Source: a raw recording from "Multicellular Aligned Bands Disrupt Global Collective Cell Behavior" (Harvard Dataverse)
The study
The authors confine primary pig aortic valve interstitial cells to microcontact-printed circular collagen islands, nominally 400 µm across, on polyacrylamide gels of about 20 kPa, and follow how the cells behave as a group. Separate experiments use 50-frame time-lapses or calcium depletion with EDTA.

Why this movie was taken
It is one of many untreated islands imaged about daily, so that islands can be compared over time. Cell type is inferred from the paper; the files are unlabelled. Medium was DMEM with 10% FBS, reportedly changed every 48 h. Grey is 10x phase contrast, about 1 µm per pixel (inferred); no fluorescence is shown, although a caspase dye was reportedly added before imaging. There are only four frames, at 0, 27.4, 50.8 and 80.1 h (culture days 1 to 4); day 1 is about 24 h after seeding. Single cells cannot be followed between frames. The island was relocated and cropped each day, so position, focus and optical contrast vary between visits; any black margin is outside the camera field. Background was evened out and one fixed contrast applied.

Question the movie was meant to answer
How, if at all, do the arrangement, shape and coverage of the cells on a confined island change over four days in culture?

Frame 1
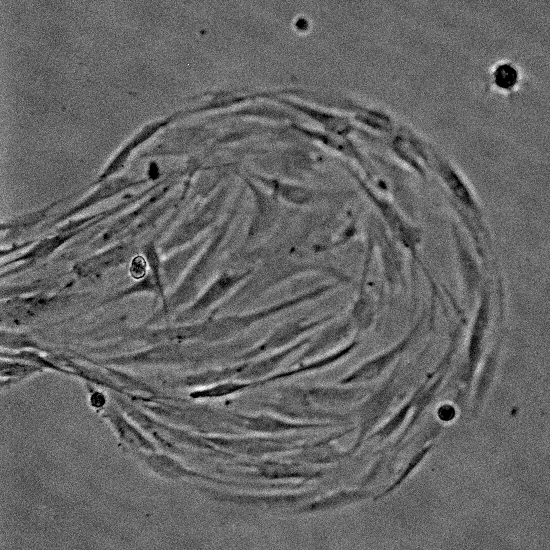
Valvular interstitial cells, the fibroblast-like cells that maintain the aortic valve's matrix, have joined into a nearly continuous sheet about a day after seeding. They normally grip collagen through integrins, pull on it with actomyosin and link to neighbours through cadherin junctions. On stiff substrates many become contractile myofibroblasts, though phase contrast cannot show that state here. The collagen disc sets where they can adhere, and the roughly 20 kPa gel resists their pull. The experiment asks whether the group keeps its arrangement and coverage over days as traction, cell-cell tension, division and loss play out.

At this stage the cells are mostly spread and spindle-shaped. Those at the rim lie end to end along the curved boundary, as elongated cells commonly do when they cannot cross an edge. Interior cells form local parallel streams that meet at different angles, so alignment is not yet uniform. Confinement is also incomplete: on one side, a broad bundle of aligned cells leaves the circle, probably along stray collagen or toward a neighbouring island, and may carry tension off the disc. One rounded, granular, two-lobed cell within the sheet could be dividing or dying; a single frame cannot decide.

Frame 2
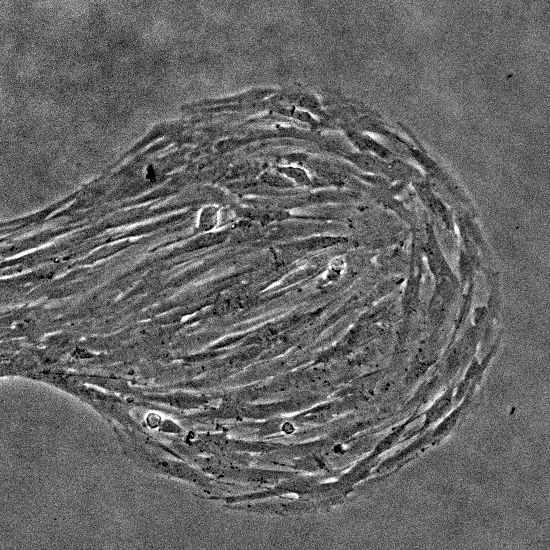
The interstitial cells have packed closer and aligned into a more coherent sheet while still covering nearly all of the disc. The crossing interior streams, including the steep cells near the bundle's base, have given way to long, nearly parallel cells that run from the bundle deep into the island; orientational order in the interior rose from about 0.5 to 0.8, where 1 would be perfectly parallel. On the opposite side, they meet cells still curving along the rim. Crowded spindle cells commonly align by steric contact. Two of three other islands in this set, without such a bundle, aligned over the same day, so the bundle is not needed for alignment, although it may choose the direction here through contact guidance or tension.

Narrower, more numerous cell outlines suggest division or inward migration, although sharper contrast today exaggerates the difference. The junction between bundle and disc now has a smooth, concave free edge, as expected if contractile cells pull along it while anchored at both ends; force was not measured. Several scattered rounded or bright-edged cells could be dividing, dying or loosening. No large gap has opened, so adhesion is broadly holding, but a few narrow, lens-shaped pale spaces between rim cells where the streams meet the far edge may be small openings.

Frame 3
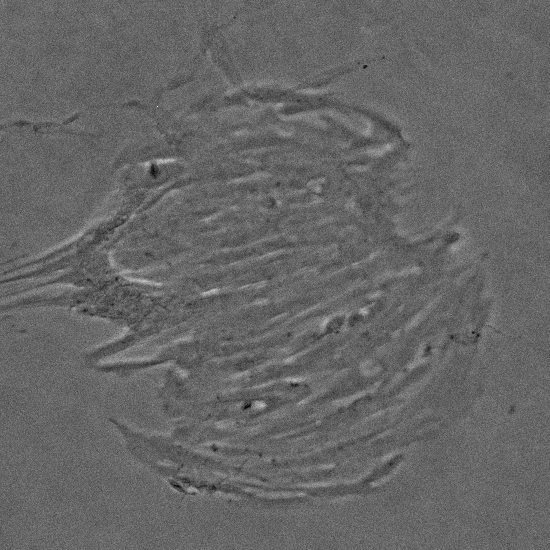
The interstitial cells no longer hold a continuous, rim-to-rim sheet: adhesion appears to be giving way at the edge while most of the interior remains attached. The ring of circumferential cells is now broken. A deep bay, about 5% of the disc, has opened on the rim opposite the bundle, and a smaller one beside the bundle's base, leaving a curved group of rim cells with a free, tapered end. Both breaks lie near the ends of the interior streams, where aligned contractile cells would pull most directly on the rim. Concave edges running between pointed, apparently anchored corners fit actomyosin tension pulling cells inward where integrin grip or cell-cell junctions fail. Death, collagen loss or disturbance during feeding could also have removed cells, and daily images cannot separate these.

The bundle has shrunk from roughly 150 µm to about 50 µm across, a strand-like neck with a granular base, so many of its cells have withdrawn, detached or been drawn together. The interior cells have become more uniformly parallel even as it narrowed, so their order does not depend on a broad bundle. Thin cells or processes now extend past the rim onto gel outside the disc. Weaker contrast prevents comparing cell number or thickness.

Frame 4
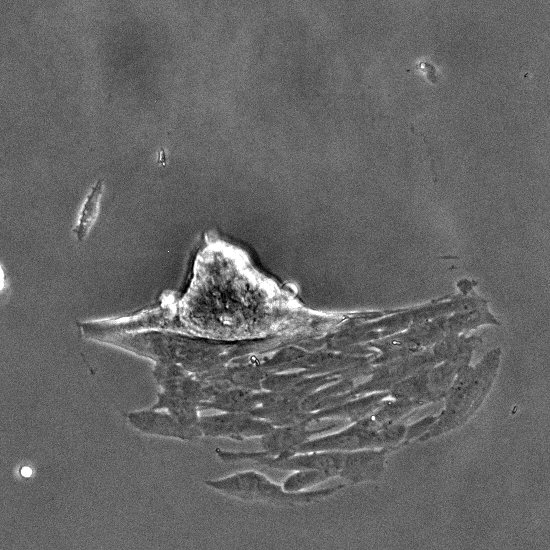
The interstitial cells have lost roughly half their sheet, and a thick, compact cell mass now sits at the new free edge; flat cells cover only about 40% of the disc and the mass another tenth. The new edge runs nearly parallel to the cell streams, from the rim beside the former bundle to the opposite rim, as if the sheet parted between side-by-side cells. The mass is phase-bright and opaque, with cords tapering toward anchored corners, so the likeliest explanation is that adhesion failed along one side and actomyosin tension rolled or drew the released cells together. Feeding could instead have started the peeling: crowded fibroblast sheets detach from their edges, can be set off by a medium change, and shrink once free (PMC13274700). The daily gap hides how quickly it happened. In other cultures, valve cells form aggregates with apoptosis and calcification (PMC10778193); neither is shown here.

The remaining strand of the bundle is gone, yet the surviving cells stay flat and share their earlier direction. The rim cells nearest the notch at the bundle's base are lost too, so the attached half is also eroding. Clear slits now separate many neighbours, suggesting weaker contacts or cell loss, although sharper contrast makes gaps easier to see. Rounded cells cling to the mass; some may be dying. Few cells remain on the bared side, so spreading or division has not refilled it.

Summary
Valve interstitial cells hold a sheet together by balancing actomyosin pull against integrin grip on collagen and junctions with neighbours. At 0 h, spindle cells covered the disc, circling the rim and forming crossing streams inside; a broad bundle escaped on one side. By 27.4 h, they were more tightly packed and interior cells had aligned into long streams continuous with the bundle. By 50.8 h (labelled 53 h), the streams were more parallel still, but the rim had broken near their ends, with concave bays between anchored corners, and the bundle had narrowed to about a third of its width. By 80.1 h, about half the disc was bare. A thick mass, with cords tapering toward distant corners, lay along a new free edge that ran nearly parallel to the streams, with flat cells beyond it. Tension exceeding adhesion at the edge is the likeliest cause, but force was not measured, and feeding flow, cell death or collagen loss could have contributed. Some fibroblast layers elsewhere retract and aggregate on soft circular patterns (PMC8478414).

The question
The movie partly answers the question. Arrangement, shape and coverage all changed on this island. Across 0, 27.4 and 50.8 h, interior order rose from about 0.5 to 0.8 to 0.9 (1 is perfectly parallel), while clear loss of coverage appeared only at the rim and only at 50.8 h. At 80.1 h, cells covered about 48% of the disc, some of them compacted into the mass, and the survivors looked broader and separated by slits, although contrast varies between days. The order, alignment before edge failure before collapse, is clear at daily resolution. The cause and speed are not. Three other untreated islands also became more aligned by 50.8 h, without an outgoing bundle, yet none lost half its sheet by 80.1 h; one opened smaller gaps. Alignment therefore looks general, while this early collapse looks more variable.

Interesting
1. The rim failed near the ends of the aligned streams, and another island with no bundle opened its main gaps near its stream ends by 80.1 h. Parallel contractile cells may concentrate pull there. The narrowing bundle could also have unbalanced tension here, since the bared side includes its base. Confidence is moderate for the place and low for the cause. Traction microscopy, and laser cutting of bundles or stream ends, would test this.

2. At 50.8 h, thin processes or cells extend beyond the disc along crooked paths; by 80.1 h most are gone and an isolated spindle cell lies near the bared side. Adhesive material may exist outside the print. I am fairly sure of the extensions, unsure of their tracks. Staining collagen and fibronectin, with hourly imaging, would show what they follow.

3. Few cells occupy the bared half at 80.1 h. Collagen may have been pulled away with the sheet, or too little time had passed for spreading. Confidence is low. Fluorescent collagen would reveal whether the print survives, and reseeding whether it still supports attachment.

